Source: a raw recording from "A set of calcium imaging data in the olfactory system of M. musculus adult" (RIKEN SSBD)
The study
In vivo two-photon GCaMP imaging of the adult mouse olfactory system, covering sensory neuron cell bodies, their axon terminals in olfactory bulb glomeruli, and mitral/tufted cells. The collection was made to compare activity during nasal airflow with activity during odors at several dilutions.

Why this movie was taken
It is one recording of many and may be uneventful. The stimulus is an increase in nasal airflow (rates unknown) under artificial sniffing, one cycle per 0.6 s (inferred). The tissue is olfactory bulb glomeruli; that the signal comes from mitral/tufted cell dendrites is inferred. GCaMP variant not recorded. Both panels show the same 410 x 24 µm strip (0.66 µm per pixel, enlarged 3x). Top: gray fluorescence, fixed contrast, lightly smoothed. Bottom: dF/F against the mean of 36-41 s, 4 µm blur: black no change, red +30%, yellow +80%, white +150% or more, blue -25%, cyan -50%. 268 frames, 0.104 s apart, each the mean of 3 scans, cover 36.0-63.8 s of a 70 s recording. Stimulus times are not recorded; onset near 43 s is only inferred from other sampled trials in the series. No motion or bleaching correction, so drift or focus change can mimic signal; the detector offset was not subtracted.

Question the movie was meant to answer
Does fluorescence in this strip change when nasal airflow is increased, and if so where, when and in which direction?

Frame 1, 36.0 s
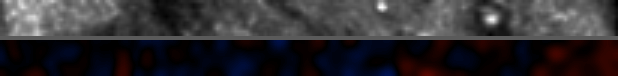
The mitral and tufted cells here are at rest, before the inferred airflow step. The strip crosses olfactory bulb glomeruli, where axons of sensory neurons expressing the same odorant receptor converge and release glutamate onto mitral/tufted dendritic tufts. GCaMP, probably in those dendrites, brightens as calcium enters with synaptic input and spikes. The mottled brighter stretches fit glomerular neuropil, and the darker bands between them could be glomerular borders or blood vessels. The compact bright spot with a dark surround, near one end, may be a cell body or a dendrite in cross-section.

Each artificial sniff lasts 0.6 s, about six frames, so sniff-locked activity could be followed. Other work shows that many mouse sensory neurons respond to mechanical pressure as well as odor, so stronger airflow could excite some glomeruli without added odor. Periglomerular and short-axon cells could instead suppress mitral/tufted cells, lowering GCaMP signal where there was ongoing activity.

For now, dF/F shows only faint, scattered rises and falls, with a slightly more continuous rise toward the end nearest the ringed spot. No glomerulus-sized domain stands out strongly. This frame belongs to the baseline window, so these deviations probably reflect noise, resting fluctuations or slight drift.

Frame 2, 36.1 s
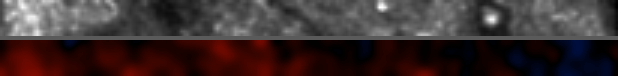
The dendritic tufts may be receiving a shared, modest rise in input, still before the inferred airflow step. GCaMP signal has gone up weakly, by less than 30%, over much of the strip, from the bright neuropil farthest from the ringed spot to past the middle. Tissue at the opposite end, beyond the ringed spot, has dipped slightly.

One artificial sniff could do this: air entering the nose excites many sensory neurons together, and GCaMP can begin to brighten within about 0.1 s. However, the rise ignores glomerular borders, so a small focus shift from brain pulsation or breathing also remains possible. Sniff drive would have to recur about every six frames.

The slight rise noted earlier beyond the ringed spot has already reversed, which supports reading it as fluctuation. One frame does not establish a response here either.

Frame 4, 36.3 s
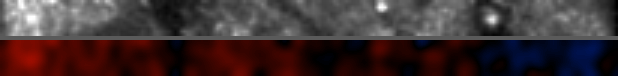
The mitral/tufted tufts hold a weak, shared calcium elevation rather than a one-frame flicker. GCaMP stays up, still under about 30%, in the bright neuropil and the middle stretch, with the bright neuropil strongest. The tissue beyond the ringed spot stays slightly below baseline, and its dip is now more continuous.

Lasting at least 0.2 s, this fits part of one 0.6 s sniff cycle: a pulse of sensory input raises dendritic calcium, and GCaMP's slow decay prolongs it. The dip could be a glomerulus in another sniff phase or under local inhibition, but tissue tilting slightly through focus would also give opposite signs at the two ends.

I earlier said the rise ignores glomerular borders; it now largely spares the dark band beside the bright neuropil. That favors a neuropil source only weakly, because the unsubtracted detector offset shrinks dF/F in dim tissue. This is still baseline, so it cannot be an answer to the inferred airflow step.

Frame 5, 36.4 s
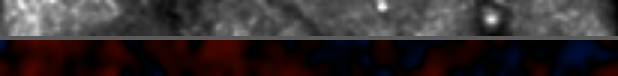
The shared rise in the mitral/tufted tufts is subsiding, as expected if it is the falling half of a sniff cycle. GCaMP signal in the bright neuropil has dropped from about 11% above reference on average to about 4%, and its outer edge is now slightly below it. A weak, patchy elevation remains there and in the stretch just past the dark band. The dip beyond the ringed spot has also shrunk and broken up.

Losing over half the rise in 0.1 s looks quick for GCaMP, but this is a small ripple on a population signal and not one isolated transient: when many dendrites stop firing together, and interneurons may curb them, the ripple can fall about as fast as it rose. The glomeruli that responded strongly in a benzaldehyde trial of this same strip fell nearly as fast as they rose within each sniff. Speed alone therefore does not mark tissue motion, although movement through focus remains possible. If sniffing drives it, a similar rise should return near 36.7 s.

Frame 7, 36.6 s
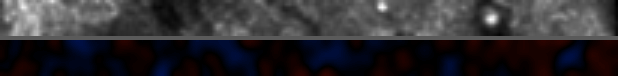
The mitral/tufted tufts have returned close to resting fluorescence, but only after the two ends of the strip briefly traded signs. Around 36.5 s, GCaMP signal fell about 3% below its reference in the bright neuropil and slightly below it in much of the middle, while tissue beyond the ringed spot rose about 2%. Now the dip has broken into small mixed patches, leaving a weak rise around and beyond the ringed spot.

Going below the reference does not by itself mean inhibition: the reference averages many sniffs, so the trough of a sniff rhythm also reads negative. Opposite signs at the two ends do not require tilting tissue either, because glomeruli can lock to different phases of the sniff; in other work tufted and mitral cells peak about 0.2 s apart after inhalation (PMC7378796). The ringed spot does not move sideways with the change, but a shift in depth cannot be excluded from one cycle. A renewed rise near 36.7 s would show rhythm. No glomerulus-sized response has emerged.

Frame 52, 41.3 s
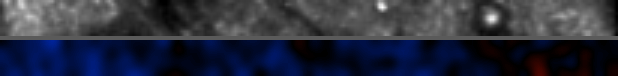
The mitral/tufted tufts keep a resting calcium rhythm locked to the artificial sniff, with no lasting change before the inferred airflow step. The rise and fall has recurred about every 0.60 s since 36 s, swinging about 6% either side of its mean in the bright neuropil, 5% in the half of the middle next to the dark band, 2% in the half next to the ringed spot, and 3% in near-opposite phase beyond that spot. Now the bright neuropil and middle are in a trough, as they were 0.6 s earlier, so the current dip is not inhibition setting in.

Sniff-driven sensory input probably produces most of this. In a benzaldehyde trial of the same strip, the bright neuropil has the same rhythm at rest but loses about four-fifths of its amplitude while the odor suppresses it; breathing motion should not stop just because those tufts fall silent. The structures also show no sideways movement at the sniff period. The opposite ends would then be glomeruli firing at different sniff phases, with at most a minor contribution from movement in depth. A real airflow response should now exceed or outlast this rhythm.

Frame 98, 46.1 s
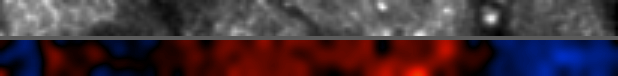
The mitral/tufted tufts answer what is probably the airflow step with a strong, shared burst of calcium that then relaxes. From about 43.8 s GCaMP climbs within 0.3 s across the bright neuropil and the whole middle. The next sniffs reach about 35%, 43% and 31% on average in the middle near 44.1, 44.6 and 45.2 s, and about 25%, 28% and 16% in the bright neuropil. By 46.1 s the middle swings between about 10% and 24%, whereas the neuropil has fallen back to a swing just above reference. Stronger airflow probably excites mechanosensitive sensory neurons, and adaptation or interneuron feedback cuts the first burst down.

Tissue beyond the ringed spot does the reverse. It had brightened by up to 10% from about 42.4 s, before the step, then lost that within 0.2 s of onset and settled about 13% below reference. Short-axon or periglomerular cells recruited by neighboring glomeruli could be inhibiting it.

Structures moved sideways by less than 0.3 µm at the burst and the middle's texture did not sharpen. The new bright points there rise with the tufts around them, and the same points respond to benzaldehyde in another trial, so they are probably dendrites. Calcium is a better explanation than displacement.

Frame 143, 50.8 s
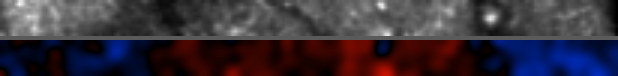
The mitral/tufted tufts in the middle stretch still hold a raised calcium level about 7 s after the onset, but a much smaller one. Averaged over a sniff, GCaMP there has sunk from about 30% in the first 1.5 s to about 14% near 46-47 s and about 8% now, with peaks near 13% at 50.6-50.7 s and troughs near 3% at 50.3-50.4 s. This early loss followed by a slower decline fits sensory neurons that adapt, or interneurons that hold the tufts back, while some airflow drive persists. Next to the ringed spot each sniff also moves calcium about twice as much as before the step, as stronger sniff-locked drive would; the swing in the bright neuropil has not grown.

The bright neuropil has lost its early rise and since about 47.2 s averages about 3% below reference, so its response was confined to the first few sniffs. Tissue beyond the ringed spot stays about 10% below reference and its rhythm is weaker, consistent with lasting inhibition.

The small bright spot sits on a local dip, but the whole strip has crept about half a micrometer, enough to explain that spot. The slow creep does not match the abrupt onset, and different changes in rhythm from region to region argue against one common movement.

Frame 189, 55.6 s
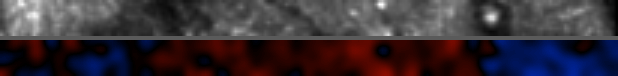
The mitral/tufted tufts in the middle stretch remain at a low raised calcium plateau about 12 s after the onset, with little further run-down since 50.8 s. GCaMP there averages about 8% over a sniff, falling near 3% at 55.1-55.2 s and peaking near 14% at 55.4 s, so the rhythm still rides on an elevated base. If this is neural, most of the adaptation or inhibition was complete within the first few seconds and sensory drive is now nearly steady. The bright neuropil still swings around a mean slightly below reference, without a sustained gain. Tissue beyond the ringed spot stays below reference all cycle, though its dip has eased from about 11% to about 7%, as if inhibition there were slowly weakening.

The rhythm rises and falls over similar times, about 0.3 s each. That symmetry does not require breathing-locked motion: glomeruli strongly activated by benzaldehyde in another trial of this strip show nearly the same shape. Slow drift has reached a little under one micrometer and can explain the small bright spot's persistent dip, but it has built up steadily while the middle's plateau has not changed with it. Recovery after airflow drops would be more informative.

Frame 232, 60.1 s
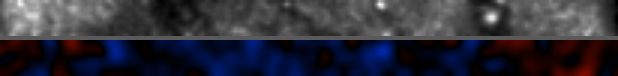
The mitral/tufted tufts in the middle stretch lose their raised calcium level abruptly, as expected if stronger airflow ended and sensory input fell. The last raised sniff peaks near 56.0 s at about 12%; GCaMP reaches reference by about 56.4 s and the next sniff produces no comparable peak. After a small rebound near the ringed spot at about 57.1 s, the middle settles about 4% below reference and stays there through whole sniff cycles. The episode has lasted about 12.5 s.

Tissue beyond the ringed spot climbs over the same second, from about 9% below reference to near it by 56.8 s and then slightly above, which fits release from local inhibition. The bright neuropil shows no drop at this step and keeps its rhythm, averaging about 13% near 59.6 s and dipping to 5% below reference by 59.9 s.

The middle's undershoot could be adaptation or lingering inhibition; bleaching could add to it but would not raise the far end. Sideways drift did not jump back when the signal did, and the middle's texture hardly changed, so a return through focus is the weaker explanation. The small bright spot's dip outlasts the raised state, in keeping with that slow drift.

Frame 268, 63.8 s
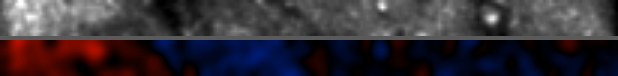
The mitral/tufted tufts in the middle stretch have stayed out of their raised calcium state, which fits sensory drive remaining lower after the inferred end of the airflow step. GCaMP there averages about 4% below reference and is mostly below it through each cycle, so the undershoot has continued since before 60 s. Lingering inhibition or adaptation could hold it down; bleaching could contribute, but both ends of the strip average above reference.

The resting rhythm continues. The bright neuropil averages about 10% near 63.2 s, falls slightly below reference by 63.5 s and recovers by 63.8 s, while tissue beyond the ringed spot rises as it falls. Over these last seconds both regions average about 6% above reference, with the largest neuropil peak, 15%, near 62.0 s. A rebound after inhibition could do this, as the bright neuropil rebounds after benzaldehyde suppresses it in another trial of this strip; slow drift is the alternative.

Overall, the strip changed reversibly: a burst in the middle and the bright neuropil, a small plateau in the middle only, and a fall beyond the ringed spot. Calcium is the more likely source, although depth movement was not measured and the airflow timing is inferred.

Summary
In olfactory glomeruli, sensory axons excite mitral/tufted dendrites while local interneurons limit them; GCaMP reports the resulting calcium. From 36 to about 43.8 s the tufts showed a weak 0.60 s rhythm, about 6% either side of the mean in the bright neuropil and in near-opposite phase beyond the ringed spot.

At about 43.8 s calcium jumped within 0.3 s in the middle stretch and in the bright neuropil. Successive sniffs averaged about 35%, 43% and 31% in the middle and 25%, 28% and 16% in the neuropil. The neuropil was back near reference by about 47 s and then averaged slightly below it. The middle sank to a rhythmic plateau, about 14% near 46-47 s and 8% by 50-56 s, then fell to reference between 56.0 and 56.4 s and stayed about 4% below it from 57.3 s. If neural, this is a strong onset followed by partial adaptation or inhibition.

Tissue beyond the ringed spot, which had brightened by up to 10% just before, fell at onset to about 13% below reference, eased slowly, and recovered by about 57 s.

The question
Yes, fluorescence changes, reversibly and by region; that increased airflow caused it is probable, because an abrupt episode of about 12.5 s fits a step, but stimulus timing was not recorded. The middle rises from 43.8 to 56.2 s, the bright neuropil rises only for the first few sniffs, and tissue beyond the ringed spot falls.

The burst is clearest near 44.6 s, the plateau at 55.6 s, the prior rhythm at 41.3 s and the later state at 63.8 s. A benzaldehyde trial of the same strip helps interpretation: it excites the part of the middle next to the ringed spot and the far end, and suppresses the bright neuropil and the near part of the middle, so these regions contain separate responsive glomeruli. Suppression there also removes about four-fifths of the neuropil's sniff rhythm, which motion would not do. Here sideways drift stayed under one micrometer, built up slowly and did not jump at onset or offset, and texture did not sharpen. Calcium is therefore the better explanation, although movement in depth was not measured.

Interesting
1. The onset burst spans about three sniffs and crosses glomeruli, but only the middle keeps a plateau. Sensory neurons could adapt at different rates, or interneurons could curb some tufts more. High confidence in the shape, low in the cause. Test: repeat steps while imaging sensory terminals and tufts together, with a calcium-insensitive red reference.

2. During the plateau the sniff rhythm doubles in the middle next to the ringed spot, stays the same in the bright neuropil and halves beyond the ringed spot. Stronger phasic mechanical drive in some glomeruli and inhibition in another would do this; one common movement would not easily. Moderate confidence. Test: vary flow and sniff rate independently, monitor nasal pressure, and compare before and after blocking glutamate receptors.

3. Airflow and benzaldehyde give different maps: the far end is suppressed by one and strongly excited by the other, and the bright neuropil the reverse at onset. Airflow drive and lateral inhibition, for example through short-axon cells that inhibit neurons in other glomeruli (PMC6565375), could produce the airflow pattern. Moderate confidence in the difference, from one trial each; low in the circuit. Test: repeat both stimuli with volumetric imaging and local GABA-receptor block.

